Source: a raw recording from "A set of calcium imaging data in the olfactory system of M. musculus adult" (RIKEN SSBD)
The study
In vivo two-photon GCaMP imaging of the adult mouse olfactory system, from sensory neurons to mitral/tufted (M/T) cells, comparing activity during nasal airflow and during odors at several dilutions.

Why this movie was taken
It is one trial of a concentration series that also includes octylamine, other dilutions and a no-odor blank. The odor is 'Pna' (probably phenethylamine) at 1:900, inferred from the file label. The mouse is living and tracheotomized, with artificial sniffing at one cycle per 0.6 s (inferred). The signal is GCaMP3 (brighter when calcium rises) in M/T cells, inferred to be dendrites in glomeruli. Both panels show the same 509 x 24 µm strip, 0.66 µm per pixel, enlarged 3x. Top: fluorescence in gray, lightly smoothed. Bottom: dF/F against the mean of 37-42 s, 4 µm blur: black no change, red +30%, yellow +80%, white +150% or more, blue -25%, cyan -50%. There are 377 frames, 0.106 s apart, each the mean of 3 scans, covering 37.0-76.9 s of a 77 s recording. Stimulus times are unknown. Motion and bleaching are not corrected, and detector offset is not subtracted.

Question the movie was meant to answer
Does M/T fluorescence along the strip change during this odor trial, and if so where, when and in which direction, and does it follow the sniff cycle?

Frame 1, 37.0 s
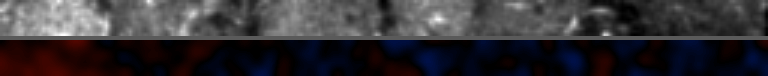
Mitral and tufted (M/T) cells, the output neurons of the olfactory bulb, each send a primary dendrite into one glomerulus, where its tuft receives glutamate from sensory axons that share one odorant receptor. Local interneurons restrain both the axon terminals and the tufts, so in other work M/T calcium can fall as well as rise during an odor. Airflow alone can also drive some sensory neurons, which lets sniffing pace M/T activity without any odor. Here GCaMP3 reports calcium in what are probably those tufts. The strip shows several finely textured patches, likely neighbouring glomeruli, separated by dark gaps that could be vessels or unlabelled cell bodies. The trial asks which of them a dilute odor, probably phenethylamine, excites or suppresses, and whether the artificial sniff rhythm persists.

The M/T cells are near their reference level, as this frame lies within the baseline window. The brightest patch, at one end of the strip, sits slightly above its own mean, by roughly 5%, across much of its width, while the other patches show only small, mixed deviations that look like noise. The raised patch may be at a high point of its sniff-coupled calcium cycle, but slow drift or tissue movement could look the same in a single frame.

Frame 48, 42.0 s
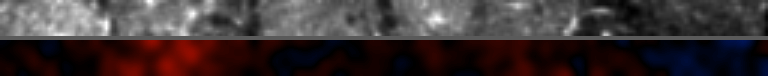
The M/T cells are being driven once per artificial sniff, and no odor response has appeared. In the brightest patch calcium swings about 5% either side of its mean every 0.60 s throughout these five seconds, so its high at the start was a sniff crest. The second, fourth and fifth patches follow the same rhythm at roughly half that size, each slightly later in the cycle, while the third moves by only about 1%. The no-odor trial of this series shows the same rhythm, so airflow is enough to produce it. In other work airflow activates sensory axons in about half of glomeruli, to different degrees (PMC13116878), which would explain the graded swings.

The second patch adds a slower rise on top: from about 41.2 s its sniff crests reach roughly +10%, while its troughs stay near baseline. More drive per sniff or weaker inhibition in that glomerulus could lift it. Slow waves of nearly this size also occur in the same patch without odor, so this need not be an odor response. Sideways movement of the tissue is far too small to cause such swings, though a change in focus is harder to exclude.

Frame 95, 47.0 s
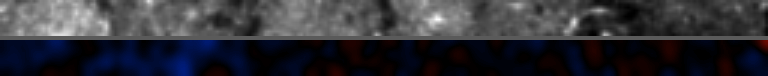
The M/T tufts of the second patch have passed through a slow calcium wave and now sit below baseline, while every sniff still drives them. Their sniff crests grew to about +12–14% at 42.5–43.2 s, then weakened from 44 s, and from about 45.9 s even the crests stayed below baseline, with troughs near −8%. That reversal within about five seconds argues against a sustained odor-driven excitation. A slow change in excitability or interneuron inhibition, specific to this glomerulus, could raise and lower its mean while the airflow-driven input continues. Similar slow waves appear in this patch in the no-odor trial.

The brightest patch keeps its steady 0.60 s cycle around an unchanged mean, still cresting at about +7 to +9% at 46.1 and 46.8 s when its neighbour is low. The two patches therefore differ in their slow level and share the sniff rhythm, with the second cresting about 0.04 s later. The third patch stays nearly flat, and the fourth and fifth only follow the sniff, so no clear odor response has appeared.

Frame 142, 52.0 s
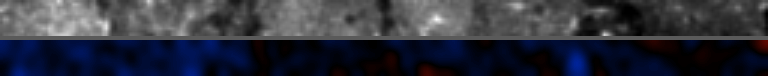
Each sniff still drives the M/T cells, around means that are slightly lower in the first two patches. The second patch averages about −4%, with sniff crests touching baseline at 47.4, 48.5 and 51.0 s and troughs near −8%, so this is a shallow, stable offset and not a growing suppression. The brightest patch also slips: its crests fall from about +7% to +1–3%, and its mean drops by several percent. The no-odor trial shows a similar slip in that patch, so odor is not needed for it; bleaching, slow focus drift or adaptation to the repeated airflow could contribute.

The patches are paced together but not exactly in step. The brightest patch leads the second by about 0.04 s and the fourth by about 0.07 s, so at 51.1 s it was already falling while the others were still up. Such small timing differences suit receptors, or their positions in the nose, that sense the same inhalation slightly differently. The third patch stays almost flat, and an odor response is still not evident.

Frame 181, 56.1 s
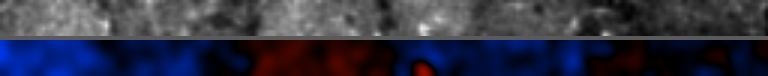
The M/T cells abruptly leave their steady sniff rhythm at about 55.3 s, and the third glomerulus begins to gain calcium. Until then all patches kept cycling every 0.60 s, the second cresting just above baseline at 53.3 and 54.0 s. The fourth and fifth patches then drop from crests of about +4 to +6% to around −3 to −6% and stay there. The no-odor trial shows a similar drop in these two patches at the same moment, so the likeliest cause is a change in nasal airflow when the odor valve switches, not odor suppression. The brightest patch also nearly loses its next sniff crest and sinks to about −14%. In the no-odor trial it rises instead, so an odor effect there is possible, although sniff timing differs between trials.

The third patch, flat until now, shows a small rise to about +5% at 55.8 s and another to about +6% at 56.1 s across its width, which could be the first weak odor-driven volleys.

In the fourth patch a bright spot dims as airflow-driven activity weakens, as it also does without odor, so part of the dimming is probably lost calcium. A point beside it brightens. The strip does not shift sideways measurably, but a small focus change remains possible.

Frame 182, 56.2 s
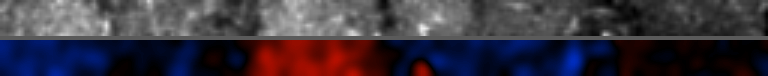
The M/T tufts of the third patch are now rapidly gaining calcium together. Within about 0.1 s their signal climbs from roughly 5–10% to about 15–25% above baseline, across the whole patch and ending near its dark borders. This extends the weak rise at 56.1 s and makes an odor-driven excitation more plausible. The likely cause is a volley of glutamate from sensory axons sharing one receptor; in other work, external tufted cells and coupling among tufts help synchronize a glomerulus in this way.

The brightest patch stays below baseline, though slightly less so, and the second and fourth change little. The excitation is therefore local, without matching new suppression next door. The fourth patch's bright spot also holds its place, so a sudden tissue shift is an unlikely cause.

A rise this fast fits within one 0.6 s sniff, but only its decay and recurrence could show sniff-locking. Airflow alone is an unlikely source: before this, each sniff moved this patch by only about 1%, and in the no-odor trial it never rises this far, even around this time.

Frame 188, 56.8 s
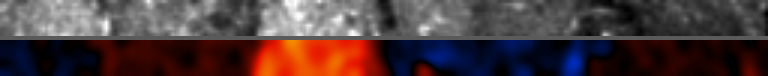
The M/T tufts of the third glomerulus are being driven in repeated volleys, each stronger than the last. After the small rise near 55.8 s, their calcium signal crested near +23% at 56.3 s, sank to about +12% by 56.6 s, then climbed within two time points to about +38%, with parts of the patch near +50%. It may still be rising. Crests a little over 0.5 s apart fit the 0.6 s sniff, with each inhalation probably delivering a burst of receptor-axon glutamate. The growth suggests odor building up in the nose, added to calcium left from the previous volley.

The first two patches follow the same rhythm weakly, lowest near 56.6 s and back around baseline now. The third glomerulus starts its new climb while the brightest patch is still near its trough, so odor-driven input probably arrives earlier in the sniff than the airflow-driven input next door. The fourth patch stays slightly negative and tissue borders hold still, so motion poorly explains this local surge. One full cycle cannot yet prove that the odor response itself is sniff-locked.

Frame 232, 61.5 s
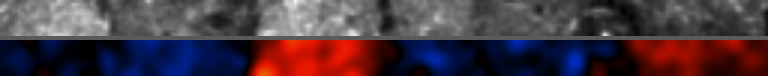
The M/T tufts of the third glomerulus hold a strong excitation that is renewed on every sniff. Their calcium crests eight times between 56.9 and 61.1 s, about 0.6 s apart, rising from about +40% to a plateau near +60%, with troughs climbing from about +22% to +35% because each volley arrives before the last has cleared. These crests come about 0.06 s before those of the brightest patch, whereas under airflow alone the third patch lagged it by about 0.1 s. The odor therefore probably advances this glomerulus's input within the sniff; the no-odor trial shows no such reversal. Since 61.3 s the signal has fallen past its earlier troughs to about +25%, so the drive is probably fading.

The far-end tufts, beyond the dark gap, are recruited more slowly: they climb from about +4% to +18% at 59.4 s, sag to +7% at 60.9 s and are back near +13%. This region is dim, so its fractional rise is probably understated. Weaker receptor input could explain the delay.

The second patch crests at about +9–12% on each sniff from 57.0 to 58.8 s, then fades to −8%; its earlier slow wave was as large. The fourth and fifth patches stay a few percent low with a weakened rhythm. Lateral inhibition may add to that weakening, but the no-odor trial shows much of the drop. The no-odor trial lacks the third glomerulus's strong rise, so an odor response is now very likely.

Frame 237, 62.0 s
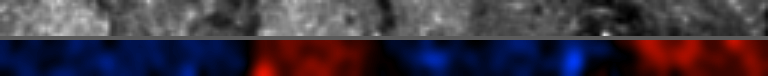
The M/T tufts of the third glomerulus ride one more small volley and then lose much of their calcium. Their signal crests near +28% at 61.6–61.7 s, then falls steadily to about +11% by 62.0 s across the whole patch. This crest is less than half the earlier plateau crests of about +60%, and the low is well below the recent ones, so the excitation is fading, through weaker receptor-axon drive, adaptation or inhibition.

The first two patches follow the same up-and-down course: the brightest goes from just below baseline to about +6% and then to about −6%, while the second rises from −8% to −2% and dips again. This is the same sniff wave that has paced them before, so lateral inhibition is not needed to explain the second patch's dip. A small focus shift could add to the common fall.

The far-end tufts crest slightly later, near +20% at 61.8 s, and are still about +14% now, so their slower response outlasts the third glomerulus's decline.

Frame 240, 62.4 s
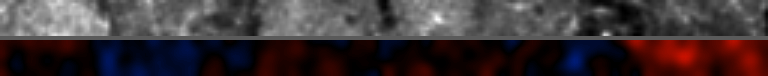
The M/T tufts of the third glomerulus keep losing calcium, even as other glomeruli recover from their trough. Their signal sinks from about +11% to only about +3% by 62.4 s, and the lingering spot at one border fades too. Over the same interval the brightest patch climbs from about −6% to slightly above baseline, and the fourth and fifth patches rise from about −6 or −7% to about +2%.

The brightest patch's return, about 0.6 s after its last crest, is the next sniff. The fourth and fifth patches do more: they regain the level they lost near 55.3 s. The no-odor trial shows a similar recovery at about this time, so the airflow has probably returned to its earlier state as the odor valve closed. The third glomerulus shows no matching rise, so its odor-related drive has probably largely gone and residual calcium is being cleared. Opposite directions also argue against a common focus shift.

The second patch recovers only slightly, from about −6% to −3%. The far-end tufts dip to about +11% at 62.1 s, then regain about +13–14%, so their excitation clearly outlasts the third's.

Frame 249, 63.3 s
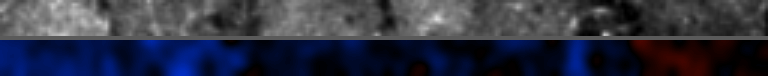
The far-end M/T tufts are now losing their excitation too, about a second after the third glomerulus. Their calcium signal falls from about +13% to +8–9% by 62.6 s, holds there until 63.0 s, then drops to about +3%, with the outermost part back near baseline. This stepwise loss suggests fading receptor-axon drive, with a weak sniff-timed input briefly slowing calcium clearance. The third glomerulus settles 1–3% below baseline without a new volley, so its response has probably ended.

The airflow-driven rhythm continues through this decay. The brightest patch crests near baseline at 62.9–63.0 s and dips to about −8 or −9% at 62.7 and 63.3 s, and the fourth patch crests at about +3% at 63.0–63.1 s. The second patch shares the dips, reaching about −9%. Sniffing therefore still moves air over the epithelium; what has been lost is the odor's extra drive, not the airflow. Sideways tissue movement is too small to account for the shared dips.

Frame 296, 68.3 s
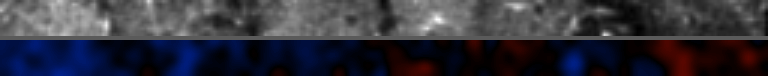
The third glomerulus's M/T tufts have stopped responding to odor and now sit about 3% below baseline for all five seconds. Even their faint sniff rhythm, about 1% before the odor, is now at or below half that size. The no-odor trial shows neither change, so this shallow undershoot is probably an after-effect: adapted or depressed sensory terminals, lingering inhibition, or calcium-driven currents that quiet the tufts.

The far-end tufts fade to baseline by about 64.4 s. They then hover a few percent above it, about +4% at 68.3 s, hardly more than their earlier fluctuations, so weak residual drive and slow drift are both possible.

The brightest patch cycles on every sniff, but around a mean that slides from about −5% to −10%, and its swings are smaller than before the odor (about 4% instead of 5–6% either side of the mean). The fourth and fifth patches have their full airflow rhythm back, around baseline, slightly later in the cycle than the brightest. The no-odor trial keeps nearly its original swing in the brightest patch, which hints at a mild after-effect there too, although bleaching or focus drift could lower the mean. The second patch stays shallowly low, as it also does without odor.

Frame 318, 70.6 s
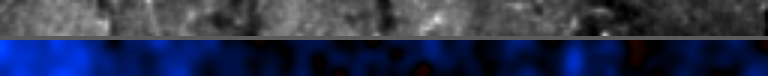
The M/T cells keep following the sniff until about 70.2 s, and then all patches that showed the rhythm start to fall together. The brightest patch has troughs of about −14 to −15% at 68.7, 69.3 and 69.9 s, exactly one sniff apart, with crests of about −6 to −8% between them. After its crest at 70.1–70.2 s it falls past its usual trough and is still dropping at −19%. The second, fourth and fifth patches turn down over the same few tenths of a second, also below their usual troughs.

A fall shared by the airflow-driven glomeruli, starting just after a crest, suggests that the next inhalation did not arrive. The same collapse begins at nearly the same time in the no-odor trial, so it owes nothing to the odor.

The far-end tufts lose their small remaining elevation by about 69 s and end near −4%. The third glomerulus stays about 3% below baseline, without new volleys.

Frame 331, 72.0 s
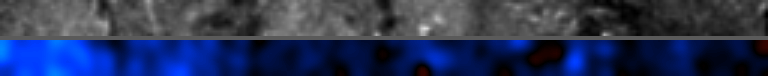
The M/T cells have lost their sniff rhythm and now rest at a lower calcium level. The brightest patch deepens from about −19% at 70.6 s to −25% by 71.2 s and then holds flat for more than a sniff cycle. The second patch settles near −13%, the fourth near −9% and the fifth near −5% or a little above, while the third and the far end sit near −5%, with no new odor excitation.

The likeliest cause is that the artificial airflow has stopped, removing the mechanically evoked input that every sniff used to deliver. The largest loss falls on the patch that followed the sniff most strongly, and the third, which barely followed it, hardly changes. The no-odor trial shows the same collapse at nearly the same time. A focus drift tilting from one end fits less well, because the fourth patch falls more than the third, which lies nearer that end. A small contribution from tissue shift remains possible, as bright and dim spots in the fourth patch have changed. Bleaching cannot act this abruptly. The baseline in this recording therefore already contained airflow-driven calcium.

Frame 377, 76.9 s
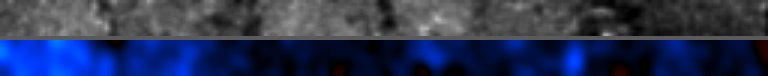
The M/T tufts have settled into a quiet state, with no new odor response before the recording ends. The brightest patch's calcium signal holds near −24 to −25% for five seconds, the second stays near −12%, and the fourth near −9%. The fifth sinks slightly from about −3% to −6%, the third glomerulus stays a few percent below baseline, and the far-end tufts near −4 to −5%.

The sniff rhythm is gone: at the 0.6 s period the brightest patch now varies by less than 0.1%, compared with about 4% just before 70 s. The no-odor trial ends in the same flat state, which strongly supports a stop of the artificial airflow at about 70.2–70.4 s. The brightest patch is then the most airflow-driven glomerulus, and roughly a quarter of its baseline signal depended on that drive. A lasting small focus shift may add to this, but it could not by itself remove the rhythm everywhere at once.

Overall, the trial supports an odor excitation of the third glomerulus at about 56–62 s, with a weaker, slower one at the far end, and clear sniff-following from the start until about 70 s.

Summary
Mitral/tufted (M/T) cells receive glutamate in glomeruli from sensory axons that share an odorant receptor, while local interneurons limit that excitation. GCaMP3 reports the resulting calcium, probably in their tufts. From 37 to about 55 s calcium followed the artificial sniff at 0.60 s per cycle, about 5–6% either side of the mean in the brightest patch, less in the second, fourth and fifth, and only about 1% in the third. The no-odor trial shows the same rhythm, so airflow probably drives it. At about 55.3 s the fourth and fifth patches dropped a few percent, as they also do without odor, probably because airflow changed when the odor valve switched. The third glomerulus then rose in sniff-timed volleys, from about +23% at 56.3 s to a plateau cresting near +60% from about 58 to 61 s, and was near baseline by 62.4 s. The far-end tufts rose later and more weakly, to about +18–20%, and were back near baseline by about 64.4 s. Odor-driven axonal input probably caused both rises. Afterwards the third glomerulus sat about 3% low, with its faint airflow rhythm reduced. At about 70.2–70.4 s the rhythm stopped everywhere and the brightest patch fell to −25%, most likely because the airflow ended.

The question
Yes, M/T fluorescence changes by region. It rises in the third glomerulus at about 56–62 s and more weakly at the far end, then fades. The no-odor trial lacks the third glomerulus's surge and shows only a brief, small rise at the far end; the trial at 1:300 repeats both responses, so odor is very likely the cause, more securely in the third glomerulus, even though stimulus times are inferred. Sideways tissue movement stayed below about 0.3 µm and cannot explain the rises. Decreases are not clearly odor suppression: the fourth and fifth patches' drop at 55–62 s and the fall at 70 s also occur without odor, although weaker sniff swings in the fourth and fifth during odor allow some inhibition. Sniff-following is clear: nearly every patch shows the 0.60 s cycle until about 70 s, and the odor response itself crests on every sniff.

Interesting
1. The odor shifted timing as well as strength. Under airflow alone the third glomerulus crested about 0.1 s after the brightest patch; during odor it crested about 0.06 s before it, and the 1:300 trial shows the same reversal while the no-odor trial does not. Position within the sniff could therefore help to signal the odor. Confidence is high for the shift, moderate for its use by the brain. Test: measure crest timing across dilutions while imaging sensory axons in the same glomeruli.

2. The most airflow-driven glomerulus was not the most odor-driven. The brightest patch followed airflow most and lost a quarter of its signal when the rhythm stopped, whereas the third barely followed airflow but responded most to odor. Mechanosensitivity and odor affinity may vary separately among receptors. Confidence is moderate, because few glomeruli are in view. Test: vary flow rate without odor, and stop and restart airflow at known times with a calcium-insensitive marker to track focus.

3. The far-end tufts responded more slowly and outlasted the third glomerulus by one to two seconds. Lower-affinity receptors, slower odor access or more tufted versus mitral signal could shape this. Confidence is moderate for the timing and low for the cause. Test: compare latency in axons and M/T cells of the same glomerulus.

